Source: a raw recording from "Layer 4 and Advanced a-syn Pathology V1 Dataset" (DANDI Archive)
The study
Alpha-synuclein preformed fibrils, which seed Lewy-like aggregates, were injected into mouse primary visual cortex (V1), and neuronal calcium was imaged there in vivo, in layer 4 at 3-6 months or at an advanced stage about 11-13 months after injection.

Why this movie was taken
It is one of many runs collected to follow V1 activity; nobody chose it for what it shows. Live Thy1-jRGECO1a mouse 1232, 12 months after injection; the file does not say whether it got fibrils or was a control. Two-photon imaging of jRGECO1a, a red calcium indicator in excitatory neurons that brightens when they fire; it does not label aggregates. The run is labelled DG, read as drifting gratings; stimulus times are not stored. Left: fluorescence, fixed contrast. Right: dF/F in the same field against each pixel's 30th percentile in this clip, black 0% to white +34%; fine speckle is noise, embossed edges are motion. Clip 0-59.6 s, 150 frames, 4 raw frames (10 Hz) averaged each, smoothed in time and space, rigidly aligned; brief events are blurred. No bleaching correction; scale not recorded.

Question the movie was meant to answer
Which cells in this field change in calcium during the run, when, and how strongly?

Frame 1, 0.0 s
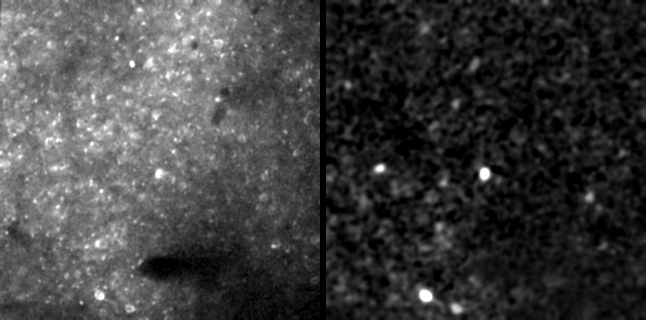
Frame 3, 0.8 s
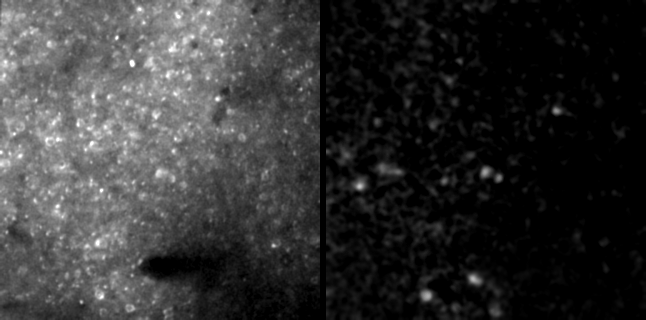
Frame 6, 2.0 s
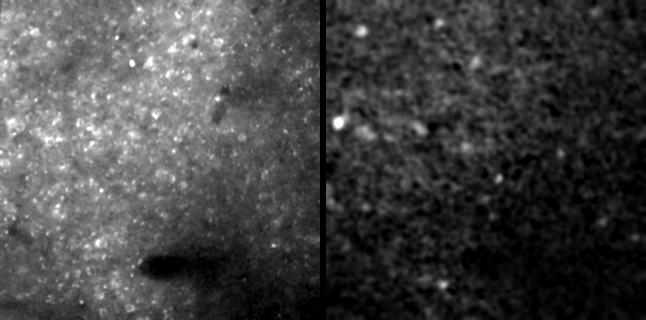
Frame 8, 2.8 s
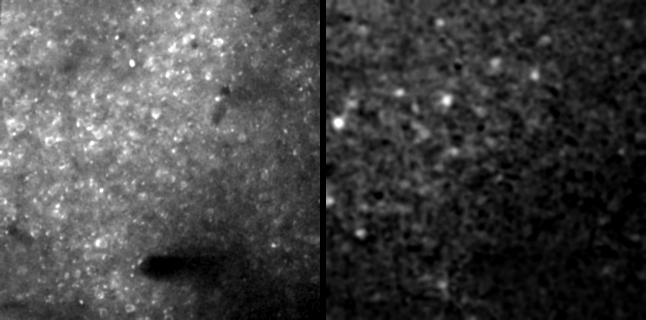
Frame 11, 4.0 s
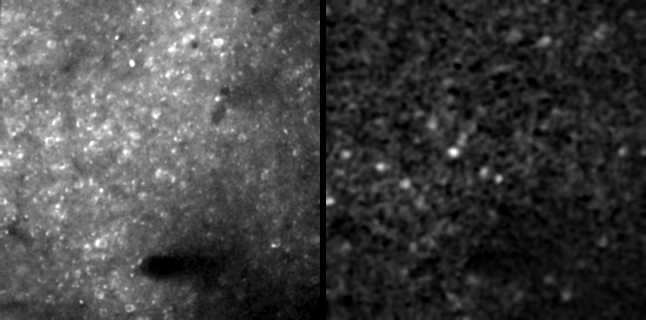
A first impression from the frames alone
Ensembles repeat every 32 s, as expected if eight 4 s conditions are shown in a fixed order. Beyond the 4 s cycle, the strongest events pair up at eight cycles. The upper soma peaks at 3.6, 15.6 and 27.6 s, then at 35.6, 47.6 and 59.2-59.6 s. The bottom-edge soma peaks at 8.0, 20.0 and 27.6 s, then at 40.0, 51.6 and 59.6 s. The central and lower-left pair of 0.0 s returns at 32.0 s, the group of 4.0 s at 35.6 s, and a left-side cell of 8.4 s at 40.8 s. The two somata use different cycles, so one global rhythm does not explain this. The inference is a repeated eight-condition sequence, perhaps eight grating directions, so part of the lost stimulus order could be recovered from the neurons. The shorter repeats in the earlier notes (0 and 20 s, 4 and 16 s) could then be opposite directions or other related conditions, which is a guess. Weaker upper-soma events at 12.2, 20.4 and 40.3 s do not follow the rule, and fewer than two full sequences are seen.

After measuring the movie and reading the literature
One mouse's visual-cortex activity patterns recur after 32 seconds
In 1 of 6 recordings, the groups of visual-cortex neurons that light up every 4 seconds tend to light up again 32 seconds later, which fits a returning visual stimulus, but some bright cells break the rule and no stimulus log exists to check it.

What cannot be tested comes first. The stimulus log is missing and only 59.6 s of a 150 s run could be opened, so no test here can prove which stimulus was shown. A search for an order shared between mice was negative at the expected alignment.

Neurons in mouse primary visual cortex that prefer one grating angle fire each time it returns. If angles come in a fixed list, the same cells should light up after each full list. The first reader saw such a return at 32 s, eight cycles of 4 s.

The return is present in this recording, as a tendency. Five of six usable pairs of cycles 32 s apart are alike and one, 12 and 44 s, is not. Average similarity is +0.13, p=0.008 after allowing for nine intervals tried, and it survives removing any one pair, the brightest 24 spots or the named cells, and a pixel test without spots. Of 150 spots, 40 repeat well at 32 s, where shuffling gives 19. Of 72 strong events, 15 have a partner 32 s later and 57 do not; 6.5 were expected.

Other evidence cuts against a strict rule. The bright left cell fires at 12 and 48 s, 36 s apart, and another pairs 7.6 with 44 s. Thirty spots also repeat well at 36 s. Peaks cited at 40.0 and 59.6 s lie on poorer frames. None of five other movies shows the 32 s return after correction, including three grating runs in which a strong sequence would usually have been found, though a weak one could be missed. One spontaneous run even has its largest, non-significant spot value at 32 s; its pixels do not show it.

The 4 s rhythm is firmer: it is present at 10 of 10 intervals in all three red-indicator grating runs, and not clearly in the two spontaneous runs or the green-indicator grating run.

I infer that returning stimuli cause the pattern (about 85%). A fixed list of eight (about 40%) and a shuffled list with chance repeats (about 40%) cannot be told apart. Averaging and smoothing act over about a second and cannot make a 32 s repeat, but the short excerpt could make a chance one look regular. The guess that 16 s means opposite directions is not supported.

Tuned, repeatable grating responses in this line are published (PMC6181368); only the interval in this run is new. Nothing here bears on alpha-synuclein.

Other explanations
1) Block-randomised or other pseudo-random order with several conditions happening to recur eight cycles apart, about 40%. For: 36 s pairs (12/48, 7.6/44 s), failed 12/44 s pair, no 32 s peak in 3 other grating runs. Against: identity pairing p=0.004.
2) Fixed sequence of another length, e.g. 12 conditions (48 s), about 7%. Lag 12 is -0.10, p=0.61; few pairs.
3) Intrinsic ensemble recurrence, about 8%. For: spontaneous run 532 gives its largest, though uncorrected, value at the same lag. Against: absent in its pixels.
4) Motion, focus or processing artefact, about 5%. Frames are 150 unique hashes; residual shifts 0.4 px or less, poor frames dropped. Averaging 4 raw frames and 1-2-1 smoothing reach about 1 s, so cannot create a 32 s repeat; the 30th-percentile baseline is one constant per pixel. Excerpting matters more: 59.6 of 150 s gives only 6 usable pairs, so chance recurrence in this window remains possible.
5) A few vivid cells: rejected.
Opposite directions at 16 s, the first reader's guess: not supported; lag 4 is -0.13 and an opposites model fits at r=0.01, p=0.43. A circle of eight with neighbours three or five places apart fits the other lags (r=0.33, p=0.0095), one of three models and chosen after seeing the lags.

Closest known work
Nearest opened: PMC6181368 (passages). Same: Thy1-jRGECO1a mice, V1, gratings in 8 directions, tuned cells that repeat across trials. Differs: anaesthetised, not a fibril study, stimulus times known. It is not evidence for this dataset's order. Left as new: only the 32 s interval in one unlogged run.
PMC8397766 (passages opened): grating responses in V1 are stable across sessions. Same: reproducible ensembles. Differs: days to weeks, known stimuli.
PMC11785254 (passages opened): cortical dysfunction after fibrils; my term search returned only a motor-cortex passage.
PMC8643497 (opening of abstract only, not opened): cortical circuit dysfunction after striatal seeding.
Search for recovering stimulus identity from neurons: nothing close among the titles returned.

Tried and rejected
First pass with a 12 s high-pass: null biased by neighbouring cycles, redone without them. Cycle phase chosen by variance fell in the response gap and lost the effect; the later phase was chosen by highest mean similarity across all lags, not by lag 8. Max-lag correction first returned NaN for three movies, including a false p of 0.0; fixed in a check. A test for the best 4 s period in a check used a 6 s detrend that favours about 4 s (it gave 4.0 s even in spontaneous run 532), so I use the undetrended contrast of a check. Cross-mouse matching gave scattered hits at other shifts (0.31, p=0.006 at -4 s; 0.28, p=0.006 at -8 s) among 30 tests, not claimed. Full 150 s run and stimulus script: not available.

